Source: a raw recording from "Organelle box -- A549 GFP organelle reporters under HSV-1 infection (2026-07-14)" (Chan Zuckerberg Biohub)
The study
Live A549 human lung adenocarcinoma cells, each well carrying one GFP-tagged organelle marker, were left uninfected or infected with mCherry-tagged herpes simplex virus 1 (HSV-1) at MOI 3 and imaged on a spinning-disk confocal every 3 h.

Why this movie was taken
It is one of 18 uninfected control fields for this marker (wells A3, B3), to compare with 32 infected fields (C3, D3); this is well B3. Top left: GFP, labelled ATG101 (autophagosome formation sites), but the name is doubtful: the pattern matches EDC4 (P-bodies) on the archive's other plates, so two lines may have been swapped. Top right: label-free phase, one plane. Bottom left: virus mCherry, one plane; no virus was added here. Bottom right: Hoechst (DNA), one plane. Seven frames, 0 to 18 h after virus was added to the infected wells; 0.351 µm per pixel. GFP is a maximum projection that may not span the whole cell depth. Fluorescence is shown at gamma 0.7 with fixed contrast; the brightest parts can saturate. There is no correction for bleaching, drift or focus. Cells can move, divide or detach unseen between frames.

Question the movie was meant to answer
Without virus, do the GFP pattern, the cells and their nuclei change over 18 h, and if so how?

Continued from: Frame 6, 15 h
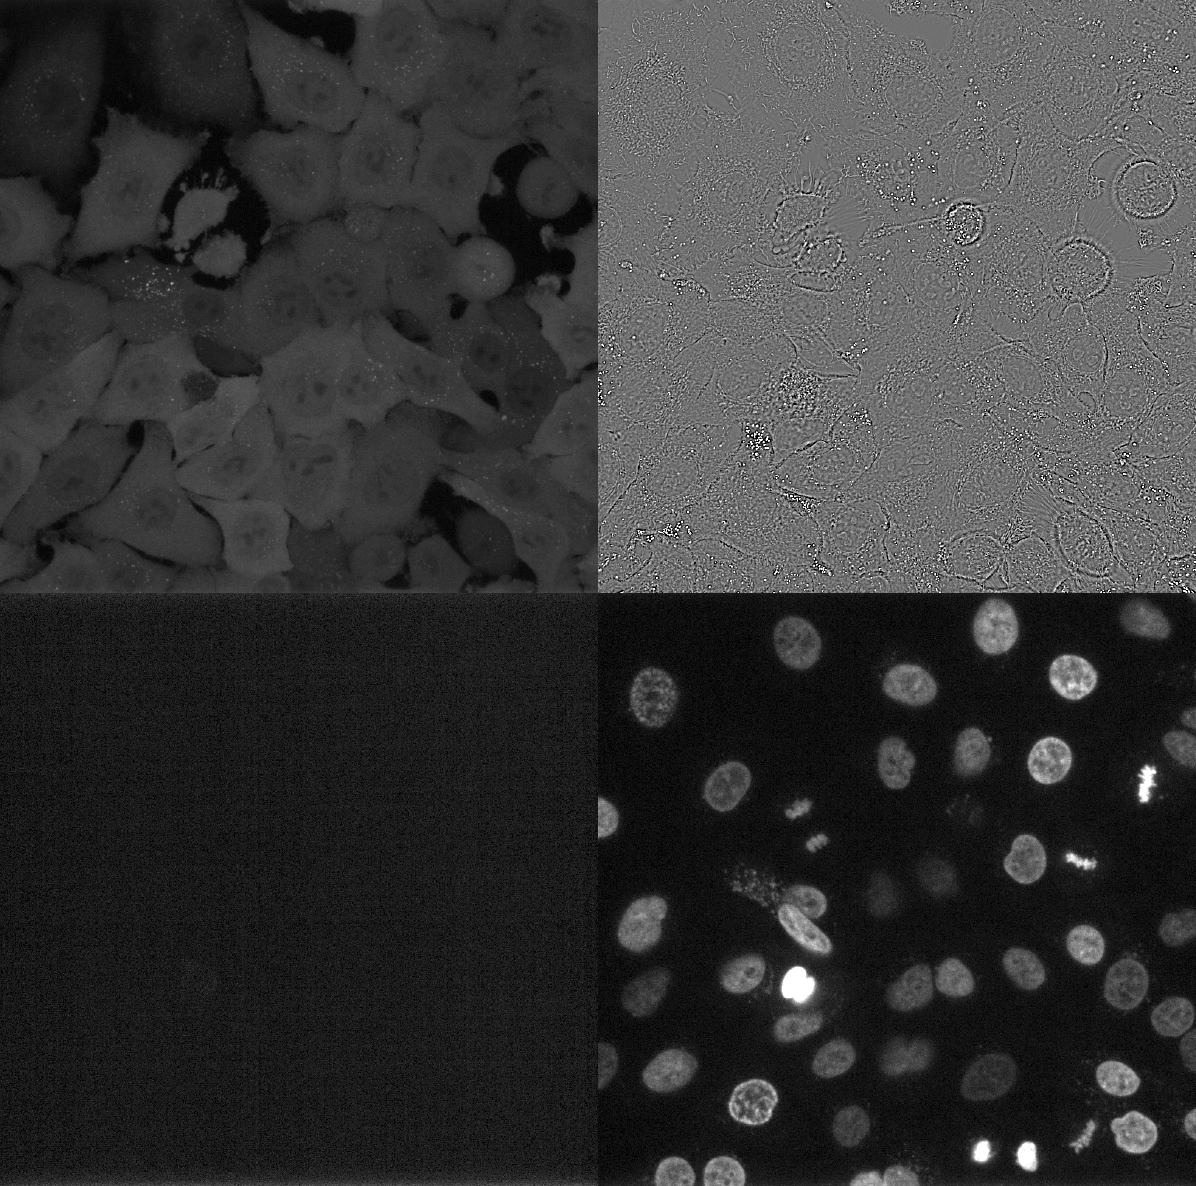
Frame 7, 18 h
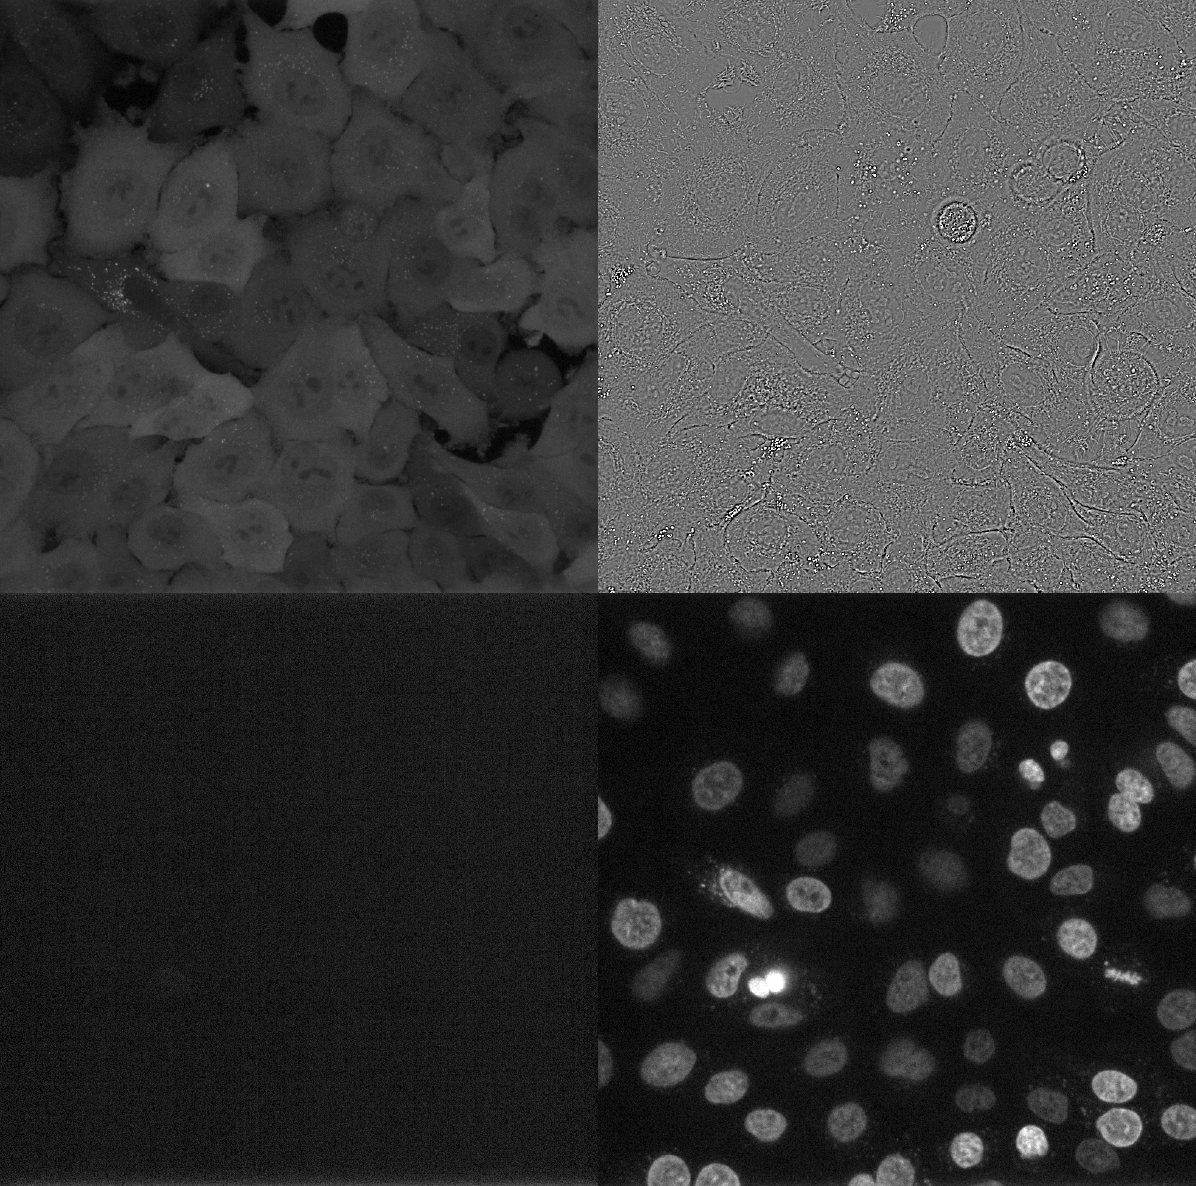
The mitotic burst seen at 15 h has run through to division. The anaphase or telophase cell is now two spread daughters with dim nuclei, and each of the three plates is replaced by a likely daughter pair, although one pair's nuclei touch, so binucleation is possible there. New divisions follow: a bright interphase nucleus has become two compact masses about 12 µm apart in two abutting round cells, fitting telophase, while another cell has rounded around a metaphase plate. Two nuclei with clumped chromatin at 15 h, probably prophase, have also given way to pairs. One belonged to a large marker-dim cell, and its marker-dim neighbour has been replaced by two smaller cells as well, so both probably divided unseen within 3 h. Respreading daughters close most gaps.

A few foci are visible in a respread daughter, and the rounded metaphase cell also holds several around its plate, so entry into mitosis does not always clear them. Elsewhere they stay sparse. The elongated cell's Hoechst puncta now hug its nucleus, still near its GFP cluster.

The dead body persists. The rounded cell does too, but its GFP now only matches the sheet around it. mCherry shows no infection, only the faint patch at the dead body. Without virus, proliferation and crowding dominate these 18 h, with isolated death.

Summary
These uninfected A549 cells are proliferating carcinoma cells that build contacts as their numbers rise. Their GFP marker forms foci over a soluble pool; the foci are either P-bodies (EDC4) or autophagosome formation sites (ATG101). At 0 h the cells covered about 62% of the field, had ruffled ends and carried many foci. By 3 h they had spread, foci had fallen to about a third per cell area and the diffuse pool had dimmed by about a fifth. Foci then stayed sparse apart from a partial, brief rise at 12 h, when focus also shifted; by 18 h they were about a sixth of the starting density and cells covered about 97% of the field.

Cells cycled throughout. One was in anaphase or telophase at 6 h and had become spread daughters by 9 h. A burst at 15 h included three chromatin plates and an anaphase or telophase cell, mostly resolved into likely daughter pairs by 18 h, when new divisions were under way. Nuclei and chromatin bodies in the plane rose from about 40 to about 60, although migration and focus also affect that count. Death stayed isolated, and mCherry showed no infection, only a faint patch at a dead body.

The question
Partly answered. Without virus, cells and nuclei do change: cells spread, divide and become crowded (0, 6, 15 and 18 h). Interphase nuclei mostly remain intact with ordinary chromatin texture, while mitosis and a few deaths produce condensed or split chromatin that infected wells should not attribute to virus.

The GFP pattern also changes, mainly from many foci at 0 h to few by 3 h, still sparse at 6 h and after. Two of three other control fields examined, one in this well and one in the other, lose foci similarly by 3 h. The third starts with few outside two strongly punctate cells and gains some by 12 h. An infected field also loses about half its foci by 3 h, before mCherry appears. Focus loss alone therefore cannot indicate infection. The diffuse pool is steady from 3 to 18 h, which argues against progressive bleaching, but the movie cannot separate true disassembly from cell flattening or focus, nor identify the marker. Several mitoses also coincide at 15 h in the other well's field that loses foci. The remaining control fields could show how typical each pattern is.

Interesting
1. The elongated cell's Hoechst puncta, few at 0 and 3 h, share a region with its GFP cluster from 6 to 18 h. About a quarter to a half of the puncta coincide with a GFP dot, roughly twice chance, and its GFP foci were already there at 0 h without matching puncta. A minority may therefore be lysosomes that trap Hoechst or autofluoresce, while most dots are probably marker. Imaging unlabelled and Hoechst-free A549 cells, with LAMP1 staining, would test this.

2. Mitotic cells differ: one plate-stage cell at 15 h and one at 18 h keep several foci around their chromatin, while two other plate cells at 15 h have almost none. P-bodies in other human cells disassemble before mitosis (PMC3534667), so persistence here may mean incomplete dissolution or a marker other than a P-body protein. Confidence in the retained foci is good, in their identity low. Full-depth imaging every few minutes, with DDX6 or ULK1-complex staining, would test dispersal and help settle the marker's name.

3. One rounded cell stays on or among its neighbours from 0 to 18 h. It loses most Hoechst signal by 6 h but keeps GFP brighter than the sheet until 9 h, then fades to match it by 18 h. It may be a dying cell awaiting clearance, or one engulfed alive (entosis). Retention is clear; engulfment is a guess. Membrane-labelled z-stacks, a viability dye and LC3 or LAMP1 could distinguish these.

